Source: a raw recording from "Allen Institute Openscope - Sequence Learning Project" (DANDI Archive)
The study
Head-fixed mice on a wheel passively watch three 2 s greyscale natural movie clips (A, B, C) while two-photon microscopy images four visual cortical areas at two depths each, before, during and after training on the fixed order A-B-C. It asks whether neurons come to predict a learned sequence, and whether this is common to several areas.

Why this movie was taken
It is one of many recordings, not chosen for its content, from a random-order session with no earlier training on record. Awake male mouse 680787, 96 days old, Cux2-CreERT2;Camk2a-tTA;Ai93: GCaMP6f in upper-layer excitatory neurons, brighter when a cell fires. Lateromedial visual cortex (LM), 259 µm deep, 16 min into the session. Left: fluorescence, fixed contrast. Right: dF/F against each pixel's clip median, 0% black to +61% white, extra smoothing. 1.21 µm per pixel; 142 frames, about 0.42 s apart, each averaging 4 raw frames, so faster changes are blurred. Motion-corrected by the authors; flickering speckle is noise; orientation may be rotated or mirrored. Onsets (s): B -1.3, C 0.8, B 2.8, A 4.8, A 6.8, C 8.8, grey 10.8, A 12.8, A 14.8, grey 16.8, C 18.8, grey 20.8, B 22.8, grey 24.8, C 26.8, C 28.8, grey 30.8, grey 32.8, B 34.8, grey 36.8, B 38.8, B 40.8, C 42.8, grey 44.8, C 46.8, A 48.8, grey 50.8, B 52.8, A 54.8, C 56.8, C 58.8. Running: 3 s means of 15-39 cm/s.

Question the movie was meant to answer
Which cells, if any, change in brightness, when, and is there any consistent relation to clip, grey screen or running?

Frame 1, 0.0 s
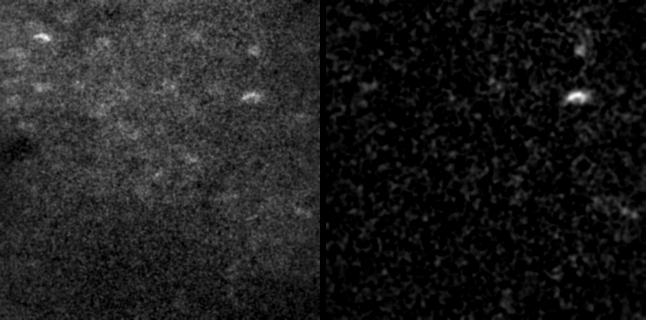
These are upper-layer excitatory neurons of LM, a higher visual area that in mice receives strong input from primary visual cortex. Cux2-Cre labels mainly layer 2/3 and layer 4 excitatory cells (PMC5604087), and at 259 µm the plane probably lies in deep layer 2/3 or near the layer 4 border. When such a neuron spikes, calcium enters through voltage-gated channels, binds GCaMP6f and brightens the cell, then is pumped out over several hundred milliseconds, so brightness is a delayed, smoothed record of firing. Excitatory cells here usually fire sparsely, driven by visual features and also modulated by running. Because clip order is random and no training is on record, this stretch can show stimulus or running responses, but not a learned A-B-C prediction.

Now, 1.3 s into clip B, the population is mostly quiet and one neuron is clearly active: it stands about 50% above its own median, with a weaker rise in a neighbour about 55 µm away and perhaps another cell near the field's edge. Its crescent shape fits GCaMP in cytoplasm around a dim nucleus. Another cell, across the field, is even brighter in raw fluorescence but absent from dF/F, so it is near its usual level, perhaps because of high expression or steady calcium. The dark patch beside the labelled cells is probably a blood vessel's shadow. One frame cannot tie the active cell to clip B.

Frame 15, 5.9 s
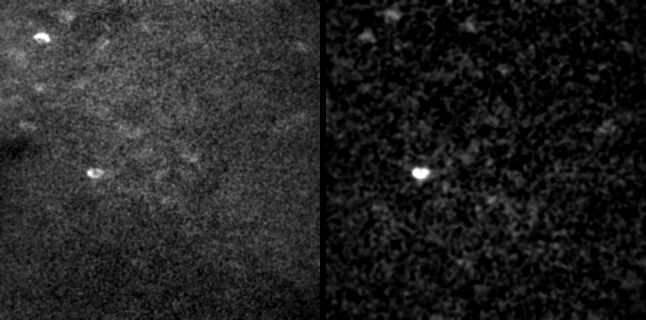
Single neurons take turns firing while most of the population stays silent. The neuron active at 0.0 s is nearly back to baseline by 0.4 s. By then, with B still showing, the cell at the field's edge, only faint before, is strongly bright; it peaks at 0.8 s, as C begins, and has faded by 2.1 s. A second edge cell follows it at 1.3-1.7 s, early in C. Another neuron appears at 5.9 s, about 1.1 s into clip A, after being silent at 5.0 s; its ring around a dim nucleus fits a somatic transient.

The cell with high raw fluorescence behaves differently: it rises at 0.8 s, is strong at 1.7 s, stays raised to 3.8 s, dips at 4.2 s, surges again at 5.0 s and falls back by 5.9 s, probably repeated spiking in two bouts. It is therefore not just a high expresser.

Its 0.8 and 5.0 s rises both come about 2.1 s after a B onset, so a response to the end of B is possible. The edge cell's rise comes back only faintly at 4.6 s, so its link to B is weak or unreliable.

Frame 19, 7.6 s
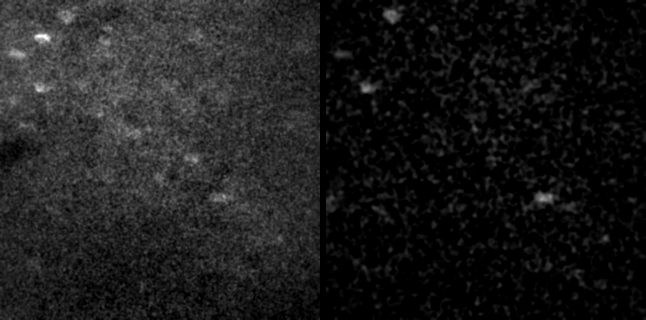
Activity keeps passing between individual neurons through the end of the first clip A and into its repeat at 6.8 s, on top of a weak field-wide rise. Diffuse signal stands about 2-4% above its median from 5.9 to 7.1 s and is back to it by 7.6 s, with clips showing throughout, so clip content, arousal or running speed must matter as well as the presence of a clip. The ring-shaped neuron dims sharply by 6.3 s and is nearly at baseline by 6.7 s, which fits a brief burst followed by calcium clearance.

At 6.3 s, 1.5 s into A, a cell about 40 µm from the persistently bright neuron, faintly raised beforehand, becomes strongly active alongside a distant neuron and a weaker third cell. All three decline by 7.1 s, though the first is still raised at 7.6 s, perhaps from a few further spikes. Three others appear at 7.1 s: one is nearly gone by 7.6 s, one is fading, and the most distant persists as another neuron rises. Different visual preferences could produce such staggering, as could spontaneous firing. The persistently bright neuron is back near its median.

The repeat of A offers a test: clip-locked firing should bring the ring-shaped neuron back near 7.9 s and the 6.3 s group near 8.3 s.

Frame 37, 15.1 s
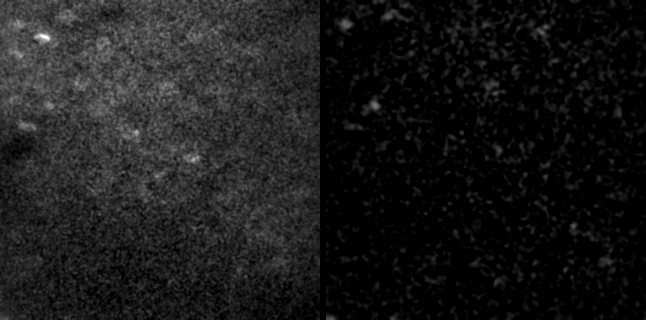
LM neurons fire one after another through the repeated A and clip C, fall nearly silent under grey, and return with the next A. Late in the repeated A, the neuron that fired at 6.3 s rises again at 8.0 s, weaker and slightly earlier in the clip; the ring-shaped neuron does not return, and at 8.4 s a different cell is active. In C, one neuron fires at 9.2 s with a central cell that peaks at 9.7 s, its neighbour joins at 9.7-10.1 s along with a bright cell at the field's edge, and the first neuron fires again, strongly, at 10.5 s. By 11.3 s, 0.5 s into grey, only one weaker cell remains and diffuse signal has dropped about 4%; by 12.6 s no cell is active, consistent with spiking stopping and calcium being cleared. Losing patterned input could explain this, but one C-to-grey transition cannot prove it.

Diffuse signal is already back at 13.0 s, 0.2 s into A. It probably comes from neuropil (axons and dendrites), whose visual responses in mouse V1 are more reliable than those of neighbouring cell bodies (PMC5519560). At 14.3-14.7 s, late in A, two cells fire strongly that were silent at this phase of the earlier As, so A drives different cells on different presentations. They fade by 15.1 s, early in the repeated A, when a cell active at this same moment of the previous repeat (7.1 s) is weakly raised: a tentative recurrence.

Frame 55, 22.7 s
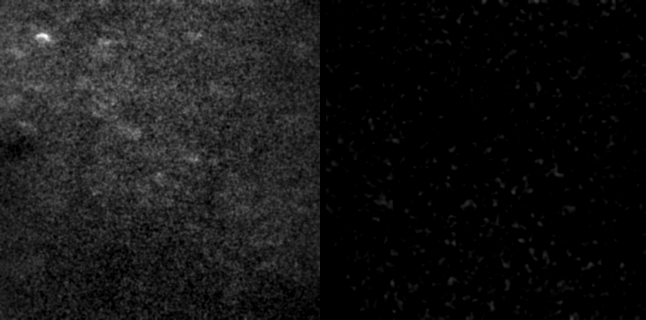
LM activity again follows patterned input: neurons fire during clips and the field falls nearly silent in grey. The neuron near the persistently bright cell, weakly raised at 15.1 s, becomes strongly active at 16.0-16.4 s, 1.2-1.6 s into the repeated A. It is the cell that fired at 6.3 s, also late in A, but it was silent in the A at 12.8 s, so a late-A preference is plausible though unreliable. It is at baseline by 17.2 s, in grey.

A faint crescent-shaped cell at 18.9 s brightens by 19.3 s, 0.5 s into C, into an elongated site, probably two touching cells. Because each time sample spans about 0.4 s, the 18.9 s trace may already be the start of that response. At 20.2-20.6 s, 1.4-1.8 s into C, one neuron with a dim nucleus is strongly raised; it is the one that fired at 10.5 s, 1.7 s into the earlier C. Its neighbour is barely raised and the bright edge cell does not return, so C recruits an overlapping but smaller group.

By 21.4 s only one faint site remains, and none by 22.7 s. Diffuse signal also drops within about half a second of grey, for the third time, strengthening the visual-drive explanation. The mouse runs throughout, so stopping is not the cause, though changes in speed could contribute.

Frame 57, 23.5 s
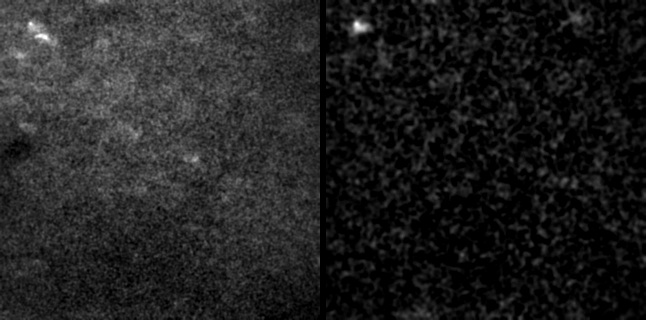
LM leaves its quiet grey state as clip B begins: a weak, field-wide rise comes first, then one neuron fires strongly. By 23.1 s, about 0.3 s into B, diffuse signal has climbed about 4% from its grey level with no dominant cell. This would fit visual input reaching neuropil and many weakly driven cells, though a change in running or arousal, or a small focus shift, could do the same.

By 23.5 s a neuron about 19 µm from the persistently bright cell has gone from baseline to strongly active within one sample, probably a burst of spikes. The bright cell itself stays near its median, so this is its neighbour's own calcium. It is not the neuron that fired late in A at 6.3 and 16.4 s, which lies about 44 µm from it, on another side of the bright cell, and is silent now, so that neuron's A preference is untouched.

The return of activity with the clip again favours visual drive. Whether this cell prefers early B can be tested near 35.5, 39.5 and 41.5 s.

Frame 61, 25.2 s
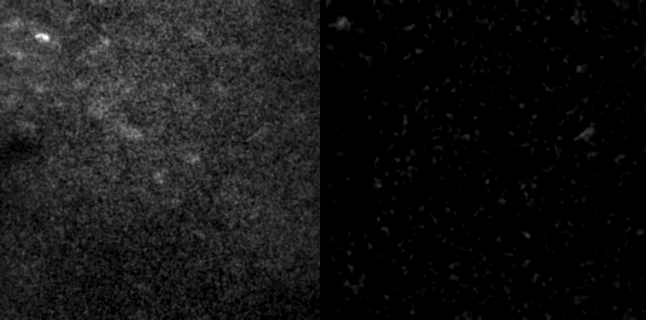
Clip B recruits LM neurons one after another, then activity collapses as grey begins. The neuron beside the persistently bright cell weakens by 24.0 s and is nearly quiet by 24.4 s, when a separate neuron farther out becomes strongly active and a central cell and another near the edge also rise. By 24.8 s, the end of B, the central neuron is stronger still and a distant cell appears as the edge cell fades, so different cells probably prefer different moments of the clip.

By 25.2 s, 0.4 s into grey, the central transient is gone and only weak sites remain, while diffuse signal falls across the field. Loss of visual drive to cells and neuropil fits, as in earlier grey periods, but so abrupt a field-wide drop could include a small focus or motion shift.

The persistently bright cell stays near its median around 2.0–2.4 s after B onset, weakening the suggested late-B response from 0.8 and 5.0 s.

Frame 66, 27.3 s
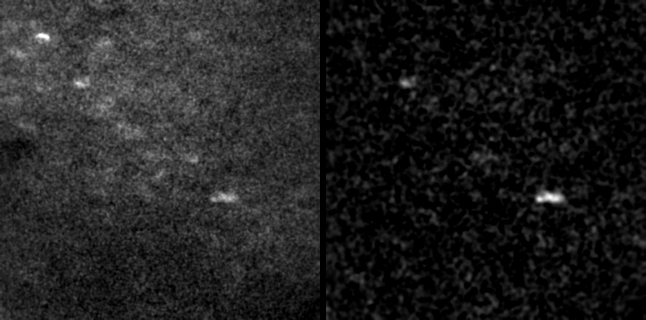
LM stays nearly silent through the rest of this grey period, then switches on again as clip C begins. From 25.6 to 26.1 s no neuron stands out. At 26.5 s, 1.7 s into grey, the edge cell that was bright at 0.8 s rises weakly and is gone by 26.9 s. With no patterned input, that is probably spontaneous firing, so grey is quieter but not completely silent.

At 26.9 s, only 0.1 s into C, an elongated site is barely raised, and by 27.3 s it is strongly active. It is the site that rose at this same moment of the previous C (19.3 s), with the same faint beginning one sample earlier, so it probably responds to the opening of C; its shape suggests two touching cells. A second neuron joins more weakly, the one that fired late in both earlier Cs and also early in C at 9.2 s. Diffuse signal rises across the field. A similar rise accompanied B's onset after grey, which favours visual drive to neuropil over chance, although running or focus could contribute. The persistently bright cell stays near its median.

The repeated C tests clip-locking of these cells near 29.3 s.

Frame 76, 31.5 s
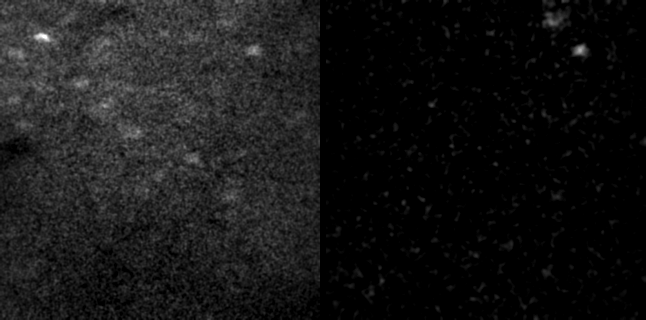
Repeating clip C gives the clearest sign so far that LM neurons follow the clip's content. Two neighbours about 38 µm apart, the pair active at 10.1 s, alternate. The neuron with a dim nucleus peaks at 27.7 s, 0.9 s into C, falls to under half that height by 29.4 s and peaks again at 29.8 s, 1.0 s into the repeat. Its neighbour, weakly active at 27.3 s, is near baseline when the first peaks, climbs from 28.2 s and stays bright across the boundary, dipping at 29.8 s and recovering at 30.3 s. The two therefore probably prefer different moments of C, the neighbour early and late, the other in between; local inhibition could sharpen the alternation, though nothing here reports it.

A more distant cell also rises at 27.7 s and weakly in the repeat, as it did about 0.9 s into C at 1.7 and 9.7 s. The elongated site active 0.5 s into C is raised 0.6 s into the repeat; its far end now dominates and fires again at 30.7 s, supporting two touching cells. Another neuron appears only in the repeat, peaking at 30.3-30.7 s. It is the weaker neighbour seen in B at 0.0 s, so C does not drive it reliably and it is not selective.

By 31.5 s, 0.7 s into grey, that last neuron is fading and the others are near baseline. The diffuse signal also drops, as expected if visual drive ends.

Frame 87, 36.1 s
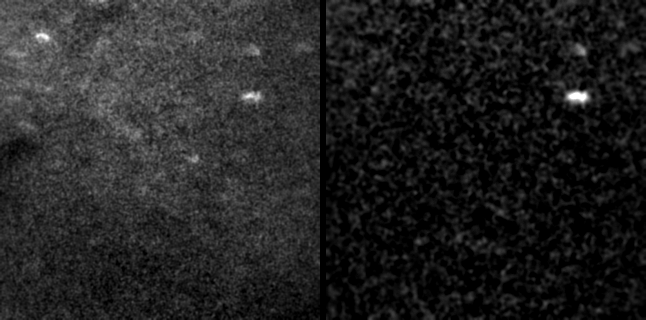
LM goes silent in the long grey period, then becomes active without any clip before B begins. At 32.4 s no cell stands out. From 33.2 s an edge cell and a central neuron rise faintly, and at 34.0 s, 1.2 s into the second grey, that central neuron fires strongly, about 50% above its median, with a second central cell, a thin process-like structure, a weaker rise in the persistently bright cell, and diffuse signal back at its clip level. All fade by 34.5 s. The central neuron is one of the pair that alternated in C, so it can also fire spontaneously. A brief arousal or running change could recruit cells and neuropil together; neither is reported at this time scale.

At 35.3 s, 0.5 s into B, one neuron is strongly active, probably from a burst. It is the cell fading at 31.5 s after the repeated C, so it is not selective for C. By 36.1 s, 1.3 s into B, it has dimmed and a neighbour dominates. These are the two neurons seen together at 0.0 s, also 1.3 s into B, with the same one stronger, so a sequence within B is plausible.

An edge cell is also raised at 35.3-35.7 s. The neuron beside the persistently bright cell stays quiet, weakening its early-B preference.

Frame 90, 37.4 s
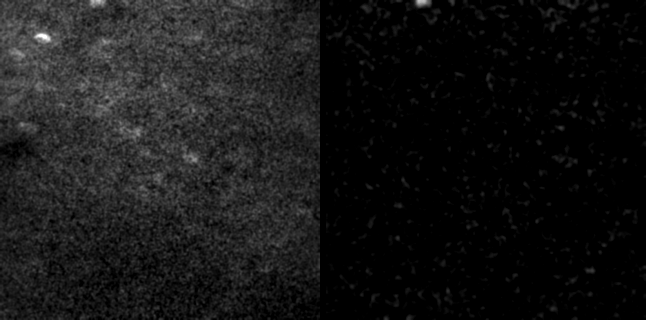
LM passes firing to a new set of neurons at the end of clip B, then falls quiet as grey takes over. The site that dominated at 36.1 s is weak by 36.6 s and near baseline by 37.0 s, so its burst was brief. By 36.6 s, 1.8 s into B, a neuron near one edge and a cell not far from the persistently bright neuron are raised.

At 37.0 s, 0.2 s into grey, the first has strengthened and a second edge cell is strongly bright. The first is the edge cell that fired at 0.4-1.3 s, and the second is the one that followed it at 1.3-1.7 s, so both return in the same order about 2-3 s after a B onset. Since C followed B then and grey follows now, the end of B is a likelier trigger than the next stimulus, though two cases could be chance. Spikes late in B, reported with GCaMP6f's delay, or a response to clip offset could explain it.

By 37.4 s only the second edge cell remains clearly raised, and the diffuse signal has dropped by more than 3%, which fits loss of visual drive. The persistently bright neuron rises weakly at 37.0 s, 2.2 s after B onset, the delay of its 0.8 and 5.0 s rises, which keeps a late-B response possible.

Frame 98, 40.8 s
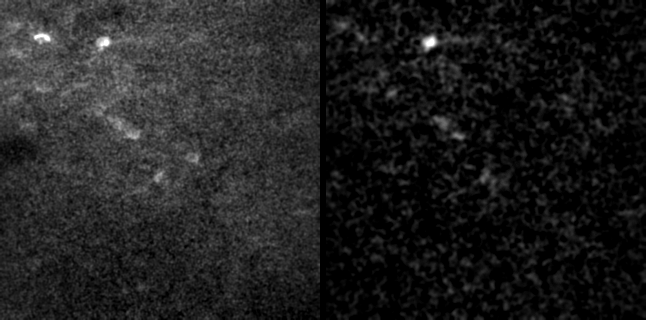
LM falls silent in grey, then hands firing from one neuron to another through clip B. The edge cell bright at 37.4 s is gone by 37.8 s, leaving only a faint central ring, probably weak spontaneous activity in the cell that also fired in grey at 34.0 s. By 39.1 s, 0.3 s into B, a neuron far across the field from the persistently bright cell has left baseline and the diffuse signal has risen; that neuron peaks at 39.5 s, 0.7 s into B, and is silent by 40.3 s. It is the neuron that fired at 35.3 s, 0.5 s into the previous B, so an early-B response has recurred. Its neighbour, which dominated 1.3 s into B at 0.0 and 36.1 s, stays quiet this time, so the pair's sequence is not reliable. A field-wide rise again accompanies clip onset, strengthening the case for visual drive.

Late in B, at 40.3 s, a neuron nearer the persistently bright cell rises, then brightens sharply by 40.8 s, suggesting continued spiking. It is not the cell raised late in B at 36.6 s, which lies over 100 µm away, so the end of B recruits different cells on different presentations. Weaker central sites join it. The neuron immediately beside the persistently bright cell shows no early response, further weakening its early-B preference. The repeat of B beginning now is a further test.

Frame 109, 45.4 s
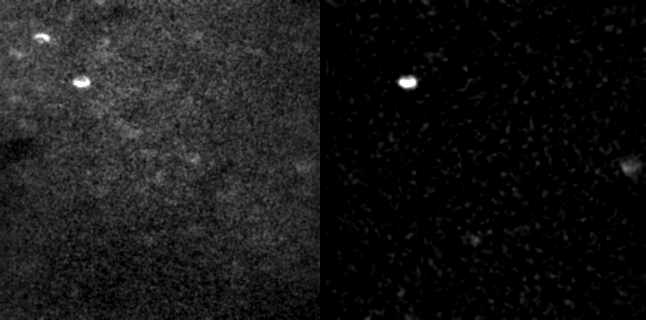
LM keeps passing firing between single neurons through the repeated B and then C, until grey silences most of the field. At 41.2 s, 0.4 s into B, an edge cell is strongly active and stays raised to 42.0 s; the neuron beside the persistently bright cell shows no clear early-B response. By 42.0-42.4 s a central neuron fires strongly. It lies about where a weak site appeared late in the previous B, so variable late-B drive is plausible. The late-B cell from 40.8 s is only faintly raised.

The persistently bright neuron surges twice, at 41.2 s and 42.9 s, each 2.1-2.4 s after one of the two B onsets, and has largely faded by 44.6 s. With its rises at 0.8 and 5.0 s and the weak one at 37.0 s, a response tied to the end of B now looks likelier, since the stimulus that followed was different on most occasions.

Late in C, at 44.6 s, a ring-shaped neuron fires and stays bright at 45.4 s, 0.6 s into grey, while the diffuse signal collapses. It is the neighbour in the C pair that fired late in C at 10.5, 20.6 and 30.3 s, so its late-C response has recurred; its partner stays silent in this C. Continued spiking or calcium clearance after a large burst could explain the carry-over. A weaker edge cell also appears in grey.

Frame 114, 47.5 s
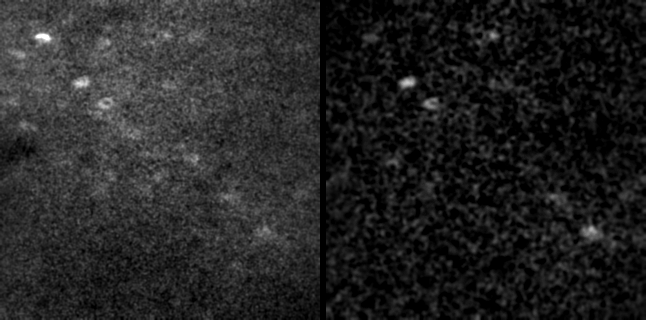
LM empties out during grey, then re-engages within about 0.3 s of clip C's onset. The ring-shaped neuron still bright at 45.4 s is weak by 45.8 s and at baseline by 46.2 s. So fast a fall favours spiking that continued into early grey and then stopped, rather than slow calcium clearance. The weaker edge cell is gone by 45.8 s. Only the persistently bright neuron is faintly raised at 46.2-46.7 s, probably from spontaneous spikes.

By 47.1 s the diffuse signal has risen field-wide, as at earlier onsets after grey, again fitting visual drive. The same ring-shaped neuron fires again, more weakly, and stays raised at 47.5 s. It was also active this early in C at 9.2, 27.3 and 29.4 s, so it responds at both ends of the clip. The elongated site rises too, in the same place as at 19.3, 27.3 and 29.4 s, always within about 0.6 s of a C onset, so a response to C's opening is now well supported, although it did not appear in every C. By 47.5 s it is fading as a cell farther out, raised at about this stage of several earlier Cs, and the second ring-shaped neuron of the pair join in.

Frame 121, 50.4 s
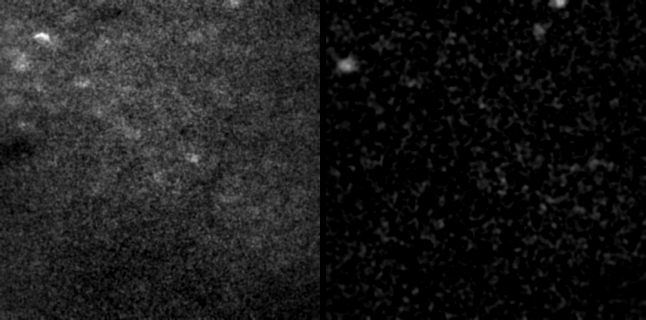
LM hands firing between two neighbouring neurons through late C, then to different cells in A. The second ring-shaped neuron peaks at 47.9 s, 1.1 s into C, while the first dips. By 48.3 s, 1.5 s into C, the first fires strongly and the second fades. These are the same two cells that alternated in the same order in C at 10 and 27-30 s, which makes this LM's most consistent clip relation so far. A more distant cell peaks with the second, also at a moment of C when it has risen before. The first is still bright at 49.2 s, in A, and weak by 50.0 s.

In A, two central-to-distant cells are active at 49.6 s, then an edge cell at 50.0 s. One of the two belongs to the elongated early-C site, so it is not selective for C. By 50.4 s, 1.6 s into A, a cell near the persistently bright neuron rises. It is not the late-A cell of 6.3 and 16.4 s, which stays silent, but the cell that fired at 8.4 s, exactly 1.6 s into an earlier A, so late A may drive more than one neuron, each unreliably.

Diffuse signal is highest at 49.2 s, 0.4 s into A, and falls by 50.4 s, about 0.4 s before grey. Diffuse signal also sank late in A at 8.4, 14.7 and 16.4 s, so clip content probably contributes, though running or arousal could too.

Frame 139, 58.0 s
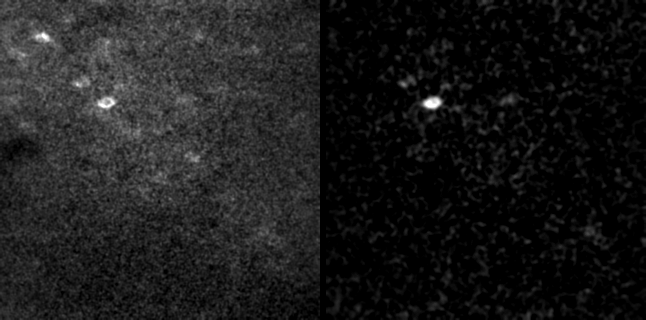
LM falls nearly silent in grey, then responds briefly in B, shows mainly diffuse activity in A, and re-engages its C pair. At 51.7 s, 0.9 s into grey, the A-driven cells are quiet and only a weak, broad distant site remains. At 53.4 s, 0.6 s into B, the neuron that fired early in B at 35.3 and 39.5 s fires strongly again, a third recurrence at nearly the same moment. By 54.2 s it is quiet and dF/F is raised across the field with no dominant cell, which fits neuropil or many weak responses. The partner that dominated at 0.0 and 36.1 s does not join. At 55.5 s, in A, only two sites stand out, weakly, and the persistently bright neuron rises modestly at 55.9 s.

By 56.7 s, just before A ends, the diffuse signal has collapsed while a clip is still showing, as it did late in four earlier As, so clip content may contribute. Both late-A candidates are quiet.

Clip C begins at 56.8 s, and by 57.2 s the ring-shaped neuron that fires early and late in C is strongly active. It fades as its neighbour rises, and at 58.0 s, 1.2 s into C, the neighbour is strongly active and the first only weakly raised. This strengthens LM's most consistent clip relation. With no training on record, it suggests stimulus preference, not sequence prediction.

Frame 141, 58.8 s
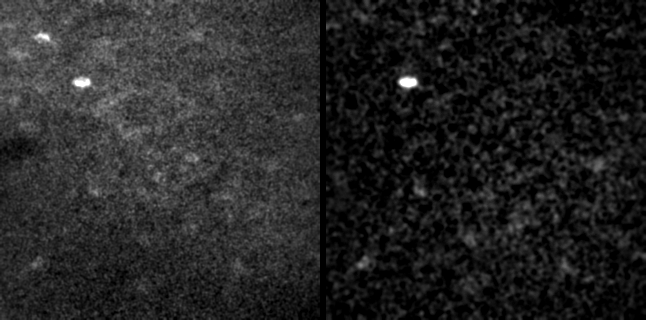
Two neighbouring LM neurons hand firing over within clip C, in the order and at the times seen in the earlier C at 47.9-48.3 s. The ring-shaped neuron drops from strongly active at 58.0 s to a faint ring at 58.4 s, 1.6 s into C, and is near baseline by 58.8 s. Its neighbour, which had already fired 0.4 s into this C and then sunk to a weak level, fires strongly again by 58.4 s and is still bright at 58.8 s, so a large burst, perhaps with continued spiking, fits. These are the same cells in the same order as before (about 1.1-1.2 s, then 1.5-1.6 s), so each probably prefers different moments of C, the neighbour having two. A third, more distant neuron peaks briefly at 58.4 s, as it did weakly near this moment of three earlier Cs.

Diffuse dF/F rises across the field by 58.8 s, just as C repeats. Because each sample spans about 0.4 s, this one may include the first response to the repeat; late-C content, running or arousal could also explain it. The persistently bright neuron stays near its median.

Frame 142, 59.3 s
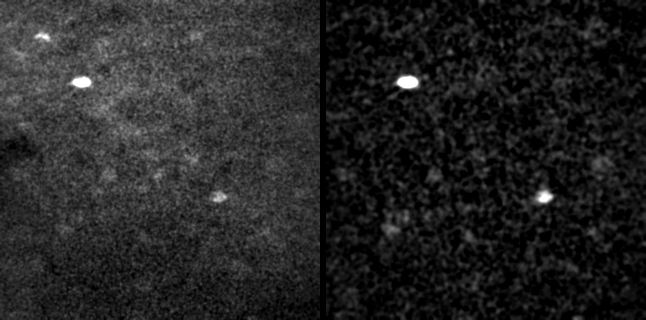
The neuron of the C pair that fires early and late in the clip keeps firing across the clip boundary, and a different cell joins early in the repeated C. The first of these is no dimmer at 59.3 s than at 58.8 s, about 80% above its median. It has now been strongly bright for about 0.9 s, so continued spiking fits better than slow clearance of one burst. Since it also fires 0.3-0.6 s into other Cs (9.2, 27.3, 47.1, 57.2 s), late-C spikes running into an early-C response would explain the carry-over. It is the neighbour that stayed bright from 28.6 to 30.3 s, so sustained activity across a C-to-C transition has recurred.

Far across the field, another neuron goes from near baseline to strongly active within one sample, 0.5 s into C, probably a burst. It is one of the two cells in the elongated early-C site of 19.3, 27.3 and 47.1 s, which again supports a response to C's opening; it also fired early in A at 49.2 s, so it is not exclusive to C. Diffuse signal changes little, and the persistently bright neuron stays near its median.

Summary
LM excitatory neurons fire sparsely: about two of the 28 followed sites are clearly raised at any moment during clips, against 0.3 in grey after its first half second, when three quarters of samples have none. Diffuse signal, probably largely neuropil, rises within about 0.3 s of most clip onsets after grey (13.0, 23.1, 39.1, 47.1 s) and falls about 2-5% below its median by 0.4-0.7 s into every grey block. It scales with tissue fluorescence and there is almost no lateral movement, so stray light or lateral motion is unlikely. Grey is not always silent: at 34.0 s several cells and the diffuse signal rise with no clip showing.

Matching positions shows that the same cells recur. In C, two neighbours 38 µm apart alternate. One fires early (9.2, 27.3, 47.1, 57.2 s) and again late (10.5, 20.6, 30.3, 45.0, 48.3, 58.4 s); the other peaks in between, about 1 s into C (10.1, 27.7, 29.8, 47.9, 58.0 s). An elongated early-C site recurs (19.3, 27.3, 29.4, 47.1 s). One neuron fires 0.5-0.7 s into B (35.3, 39.5, 53.4 s).

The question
Largely answered for clip against grey, partly for individual cells. The best clip relation is the C pair: the early-and-late neuron fires strongly in seven of eight complete Cs, its partner clearly in five. A more distant cell rises in all eight, often weakly. The early-B neuron is strong in three of six Bs sampled early, and also fires in C (30.7 s), so it is not selective. Its neighbour was stronger 1.3 s into B twice (0.0, 36.1 s) but not otherwise. The steadily bright cell rises about 2.0-2.5 s after B onset in six of seven Bs. Two late-A cells recur inconsistently. These cells were picked out afterwards in one minute, so they need testing on the full session. Running averages over 3 s track diffuse signal only weakly, and the mouse never stops; effects of running cannot be settled. Learned prediction cannot be tested in this random-order session.

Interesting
1. The C pair fires in a fixed order, early neuron, partner, then early neuron again. Different receptive fields or features are likely; local inhibition could sharpen the alternation. Fairly sure of order and identity, unsure of cause. The partner was silent in both Cs that followed B (0.8, 42.8 s), perhaps history dependence, perhaps chance. Test: map receptive fields and sort all Cs by preceding stimulus.

2. The steadily bright cell may respond to the end of B whatever follows (0.8, 5.0, 37.0, 41.2, 42.9 s), although it failed at 24.8 s. Late-B content or clip offset could drive it. Moderate confidence. Test: average all Bs, split by next stimulus, and cut B short.

3. Diffuse signal sinks late in A before the clip ends, in five of six As. A similar average decline appears in this mouse's PM and, more weakly, in another mouse's LM, so clip content is likelier than a focus shift. Low to moderate confidence, because B sinks somewhat too. Test: average neuropil over all As against axial motion, running and pupil.

